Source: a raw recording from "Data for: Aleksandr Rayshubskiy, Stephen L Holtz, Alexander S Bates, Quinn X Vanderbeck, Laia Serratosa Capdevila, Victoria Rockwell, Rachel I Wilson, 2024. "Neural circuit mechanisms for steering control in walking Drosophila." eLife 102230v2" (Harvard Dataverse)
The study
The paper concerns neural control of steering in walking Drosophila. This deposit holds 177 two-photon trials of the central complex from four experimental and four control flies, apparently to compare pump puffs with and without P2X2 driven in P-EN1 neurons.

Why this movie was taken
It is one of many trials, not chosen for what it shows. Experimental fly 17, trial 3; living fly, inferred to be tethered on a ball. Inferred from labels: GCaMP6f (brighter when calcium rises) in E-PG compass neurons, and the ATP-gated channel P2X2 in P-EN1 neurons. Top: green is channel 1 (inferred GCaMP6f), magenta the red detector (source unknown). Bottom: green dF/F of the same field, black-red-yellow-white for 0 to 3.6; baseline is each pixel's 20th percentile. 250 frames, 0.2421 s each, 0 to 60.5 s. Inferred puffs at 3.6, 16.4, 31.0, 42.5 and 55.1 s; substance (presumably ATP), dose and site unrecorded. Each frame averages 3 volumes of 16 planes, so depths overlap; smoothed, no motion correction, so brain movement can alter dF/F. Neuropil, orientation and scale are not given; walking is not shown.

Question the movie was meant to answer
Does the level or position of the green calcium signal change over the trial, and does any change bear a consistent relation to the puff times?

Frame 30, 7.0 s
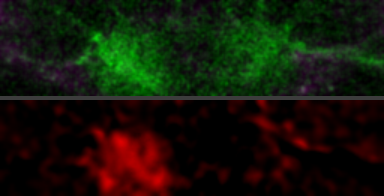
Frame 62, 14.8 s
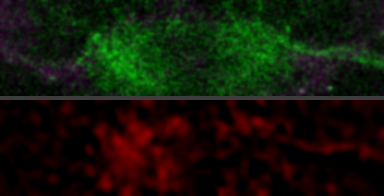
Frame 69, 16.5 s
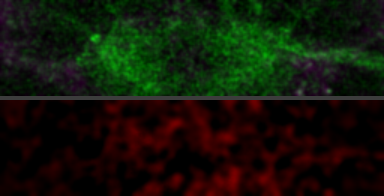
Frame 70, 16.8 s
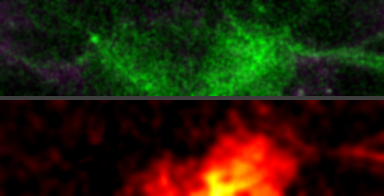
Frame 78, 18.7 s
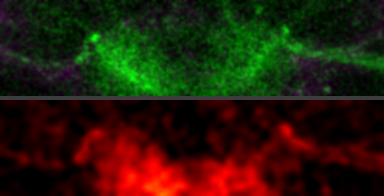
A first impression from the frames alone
The puff response becomes two-lobed, and the surviving lobe matches the direction of return. The lower-neuropil response shows two foci flanking the midline at 5.1, 17.3, 18.7 and 56.9 s, and the notes report the same at 44.5 s. After puffs 1, 2 and 4 the far-side lobe survives and the bump goes directly to the far flank. After puff 5 the far-side lobe fades by 57.3 s and the bump climbs the bundle side. Puff 3 is stronger on the bundle side at 32.8 s and also climbs there. In known circuitry, left and right P-EN cells push the bump in opposite directions, so ATP reaching both sides could split one bump into two competing ones, and a small imbalance would choose the route. This offers one mechanism for both the two-lobed phase and the two routes. The split may instead be an anatomical gap, the cut-off lower edge, GCaMP6f decay during a handover, or a depth shift.

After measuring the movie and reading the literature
Twin glow after puff is mostly display artefact
A chemical puff throws the fly's compass signal to the bottom of its ring, where it looks like two spots largely because the tissue between them is dim, and in ten puffs to one fly the early balance of those spots did not predict which way the signal later left.

First, what could not be tested: single planes, the ring below the frame, P-EN activity, puff laterality, axial motion and walking. The route test rests on ten puffs in one fly.

Flies keep a compass as a bump of activity in E-PG neurons around the ellipsoid body. Here ATP drives P-EN1 neurons, which push that bump. The first reader saw two lobes beside the midline and proposed that left and right P-ENs made two competing bumps, the winner choosing the route of return.

The response is real: 10 of 10 puffs in two trials of this fly lit the lower ring at nearly the same place. The source paper says the bump tended to jump to one location, and that compensatory turns return it by either path.

The two lobes are largely optical. Resting fluorescence is bright on the flanks and dim at the midline, so a broad rise looks double in raw brightness. The display should cancel this but floors its divisor, at 1.65 times baseline at the midline and about equal on the flanks. Without the floor, the dip is under 0.20 in 38 of 40 puff windows; frame 22 falls from 0.42 to 0.08. A simulated single bump gives about 0.25 floored and 0.03 unfloored; a well-separated pair keeps 0.54.

Against this, 12 of 31 chosen frames with a displayed dip keep at least 0.20, mostly weak or handover frames. Displayed dips at frames 22, 75, 76 and 78 are deeper than the single-bump simulation, and a pair 60 px apart would leave only 0.13. A close pair is therefore not excluded. Averaging three volumes and 16 planes could also blur or create a split.

The choice rule fails. Balance at 0.4-1.2 s is unrelated to return side (Spearman -0.14, p=0.70, n=10). A relation at 1.9-2.4 s (0.66, p=0.037) overlaps the return and is circular. Puff 4 was the most right-biased of this movie and went left; after puff 1 the right lobe outlasted the left, then the left flank lit.

Two flanks do co-exist at handover, most clearly in trial 4 frames 244-245 (0.54-0.75). With an assumed decay removed, new activity there is on the left only, but at frame 183 here both sides are positive, and sweep and jump are not separable at 0.24 s per frame.

In frames viewed, flies 19 and 22 showed one lobe. The control had no consistent response, with one large rise in nine puffs. Opposite P-EN shifts make bilateral broadening plausible; that is inferred. I rate the split a baseline and display artefact over a response already reported in PMC12279373.

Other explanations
1. Left and right P-ENs make two competing bumps and the balance sets the route (about 7%). For: left and right P-EN axons are oppositely shifted, ATP was aimed at the bridge centre, a pair 60 px apart leaves only a 0.13 dip. Against: no early prediction over 10 puffs; puffs 1 and 4 contradict it. For, weakly: at 1.5-2.0 s the unfloored centroid is further left in 20 of 25 left-return/right-return pairs (a check values, counted by hand), but puffs 2 and 4 are already moving then.
2. Bilateral P-EN input makes a broad or closely paired bump without choosing the route (about 20%). For: deeper-than-simulated displayed dips; half-maximum roughly x 170-280. Against: width is not separable from projection.
3. Co-existing flanks at handover are fading indicator plus a new bump (likely for frames 27, 79, 184, 185 here and 244-245 in trial 4). After subtracting 0.65 of the previous frame, L and LU are positive (0.07-1.14), R negative except +0.23 at frame 27. Against: at frame 183 here and 27-28 in trial 4 L and R are both positive (R 0.37, 0.38, 0.17), so overlap of activity is not excluded. The 0.65 is assumed.
4. Motion or depth shift as main cause (about 5%). Red-channel in-plane shift after puffs is under 0.5 px; axial shift is untested.

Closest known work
Nearest: PMC12279373 (opened, passages), the same experiment. Same: jump to a nearly fixed place, return by either path. Left as new: only the check that the displayed split is largely a baseline and floor effect and that early lobe balance did not predict route in 10 puffs; no new biology.
PMC5440168 (opened, passages): left and right P-EN axons are oppositely shifted relative to E-PGs, and one E-PG bump appears as two in the bridge; same circuit logic as the proposed mechanism, no bilateral puff splitting a ring bump in the passages read.
PMC10881393 (opened, passages): virtual heading displacement then corrective turns; different perturbation.
PMC9286743 and PMC9584540 (openings only, not opened): ring-attractor and multi-bump models.
Green et al. 2019, cited by the source as the published procedure: the id I tried was not in the open collection, so unread.

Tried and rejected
Early lobe balance as predictor: not found in 10 puffs; unfloored early centroid overlaps (left returns 209.8-221.0, right 210.8-219.9). Pre-puff asymmetry: Spearman -0.14, p=0.70. In-plane motion: red shift after puffs under 0.5 px; green registration had outliers up to 5.8 px. Could not be run: single volumes or planes, full ring below the frame, axial motion, P-EN calcium, puff laterality, walking. Trial 4 puff 1 returns left only about 4 s after the puff, so its outcome index was 0.01, and puff 4 is weak; both blur the route test. Frames for the dip test were my choice, not all frames. Literature: eight searches returned no bilateral P-EN stimulation with a two-bump response. PMC5320684 was a wrong id.

